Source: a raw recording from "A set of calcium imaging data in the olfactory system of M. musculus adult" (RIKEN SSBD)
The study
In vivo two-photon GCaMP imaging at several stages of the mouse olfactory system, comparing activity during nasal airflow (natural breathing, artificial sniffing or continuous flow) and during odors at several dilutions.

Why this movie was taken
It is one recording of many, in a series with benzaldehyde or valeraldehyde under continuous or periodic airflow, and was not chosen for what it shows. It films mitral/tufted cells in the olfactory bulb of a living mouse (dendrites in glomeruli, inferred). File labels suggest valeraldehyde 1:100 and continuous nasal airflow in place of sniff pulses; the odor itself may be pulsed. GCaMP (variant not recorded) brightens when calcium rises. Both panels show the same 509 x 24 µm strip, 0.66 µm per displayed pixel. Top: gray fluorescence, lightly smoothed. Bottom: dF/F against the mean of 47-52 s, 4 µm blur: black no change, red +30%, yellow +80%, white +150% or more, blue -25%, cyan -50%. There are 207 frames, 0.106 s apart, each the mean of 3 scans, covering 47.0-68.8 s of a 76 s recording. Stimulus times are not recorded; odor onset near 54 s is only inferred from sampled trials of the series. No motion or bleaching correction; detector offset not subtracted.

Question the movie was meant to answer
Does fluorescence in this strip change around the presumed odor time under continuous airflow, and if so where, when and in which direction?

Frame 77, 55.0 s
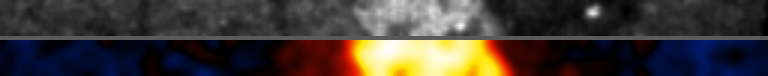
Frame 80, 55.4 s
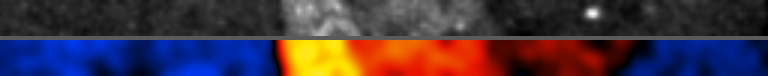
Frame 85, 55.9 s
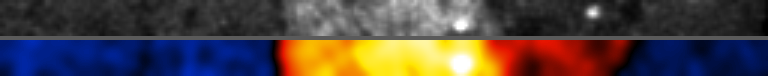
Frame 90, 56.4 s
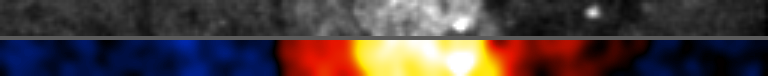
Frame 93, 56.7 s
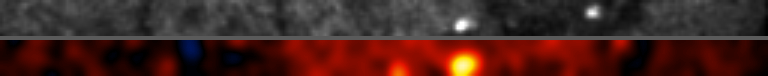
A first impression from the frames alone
A cell-sized element joins its glomerulus at the first burst but starts accumulating calcium only from the second. Seen: in the first burst the structure rises and falls with its surroundings. From 55.7 s it exceeds them, and it stays near 100% or more between bursts. After the last burst it holds about 120-140% until 61.9 s, then declines slowly. Inference: slow indicator clearance alone should also have slowed the first decay. That points to a change of state between bursts one and two, such as prolonged firing, a plateau potential, or spiking that begins only after facilitation. If real, one element turns separate input pulses into a sustained signal while the surrounding tufts follow each pulse.

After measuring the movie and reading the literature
Two spots stay lit only after pulse two
In one mouse smell-processing unit, a cell-sized spot and a second nearby spot brighten and fade with their surroundings at the first odor-evoked burst, but from the second burst on they stay bright between bursts and afterwards, in both repeats of the odor under continuous air.

The cause could not be tested: there are no spikes, no z-stack and no trials with a single valeraldehyde pulse. Two checks also count against the reader's wording. More than one structure behaves this way, and part of the effect could be a fixed nonlinearity of cell or indicator.

When valeraldehyde arrives under continuous air, the glomerulus fires ten calcium bursts about 0.6 s apart. A spot about 7 um across (blur included) at its edge rises and falls with the dendrites in the first burst, both halving in 0.21 s. From the second burst it no longer empties between bursts. In 2 of 2 trials all nine later troughs exceed the first, 18 of 18. Its core clips at display white, so unsaturated rim pixels were used: 29% above baseline after burst 1, 219% after burst 2 in movie 116. The dendritic burst was no larger the second time. Alignment, peak position and a steady neighbour rule out movement, and averaging three scans cannot create this.

A second spot in the same glomerulus does the same (+2.03 against +1.90 in 116; +0.68 against +1.02 in 117). In 116 ordinary patches rise too, but less (at most 0.87).

Slow clearance alone fails: it predicts first troughs of 0.096 and about 0.14, observed 0.039 and 0.022. A saturating model does better, and better still if burst 1 delivers only 0.30 or 0.12 of its share. However, the fixed saturating model nearly fits in 117 (0.047), and a linear model with free burst-1 gain gives the wrong direction in 116 (1.55). A growing drive is therefore favoured, not shown.

Under periodic air, in 2 of 2 trials, the spot is already bright from odorless pulses; troughs climb gradually over about four bursts and remain raised to the end. That is build-up, not a switch. After continuous-air odor the half time is 2.33 s in one trial and 1.13 s in the other, and only the first shows a flat phase, so a plateau potential is weakly supported. With benzaldehyde, one large response leaves no excess in 2 of 2 trials, which does not test a second.

The nearest opened paper, PMC8059884, reports facilitating and tonic glutamate signals over inhalations for whole glomeruli; PMC4219419 reports slow, heterogeneous glomerular interneurons. What remains new is local: small structures leaving their tuft's rhythm at burst two. One field, one glomerulus; the source paper could not be read.

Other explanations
1. Slow clearance with linear input. For: tails of 1-2 s; most later bursts fit. Against: over-predicts trough 1 in 2 of 2 trials, 2.5-fold and over 6-fold. About 5% alone.

2. Fixed cooperative indicator or spike threshold, no change in drive. For: Hill beats linear in both trials (BIC by 62 and 83) and nearly fits trough 1 in 117; graded periodic build-up. Against: misses trough 1 about threefold in 116; tuft input no larger at burst 2; worse BIC than with reduced burst-1 gain. About 30%.

3. Plateau potential or persistent firing. For: about 1 s flat excess after the last burst in 116; raised level 6 s or more after odor in the periodic trials. Against: no flat phase in 117 (1 of 2); dips at every burst; no spikes recorded. About 10%.

4. Overlap: the first-burst signal is tuft blur and the cells are silent until burst 2. For: rim/tuft 0.69 in burst 1. Against: same peak pixel throughout; spot minus ring rises about 0.12 to 0.38 in burst 1. Not excluded; it would change 'joins at burst 1' but keep late recruitment.

5. Movement into focus: sub-pixel shift, steady neighbour, same burst number in a second trial. Below 3%.

6. Display clipping: excluded for the rim, not for the core. Below 2%.

Percentages of 2 and 3 overlap with the favoured reading.

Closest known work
Nearest opened: PMC8059884 (passages). Successive odor inhalations give nonlinear glutamate signals onto MT dendrites, including facilitating, tonic and slowly returning ones; ET-cell entrainment is proposed. Same: growth over repeated inhalations, offset tails. Differs: whole-glomerulus level. Left as new: two small structures departing from their own glomerulus's phasic tuft at burst two.

PMC4219419 (opened, passages): glomerular interneurons decay more slowly and heterogeneously than tufted cells, with diverse courses in long odors. Differs: no burst-by-burst change shown in the passages read.

PMC6597857 (opened, passages): prolonged MT excitation outlasting input; PG cells brief. Differs: averages at 0.25 Hz.

PMC3578271 (opened, passages): juxtaglomerular ON/OFF/inhibited responses around the glomerulus; no second-pulse onset found.

PMC3610170 (opened, passages): temporal summation of single-sniff responses with habituation; differs, as summation fails here at burst 1.

PMC7378796 (opened, passages): sniff-locking in GCaMP; no such element found.

PMC5890244 (abstract only): sister MT cells are temporally diverse.

PMC6772924 (long-lasting mitral depolarizations, Carlson 2000): not openable.

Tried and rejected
Core amplitudes (clipped; replaced by rim pixels). Shift and focus change (rejected). Linear clearance (fails at trough 1, 2 of 2). Linear model with free burst-1 gain: contradictory (1.55 in 116, 0.31 in 117). Fixed Hill model: not rejected in 117, poor in 116. Benzaldehyde as control: one large response leaves no excess at 57 s (rim 0.200, 0.194 from 0.175; tuft 0.229, 0.244), but tests one pulse only. Strict on/off switch: not supported in the periodic trials. 'One element only': rejected by the second spot.

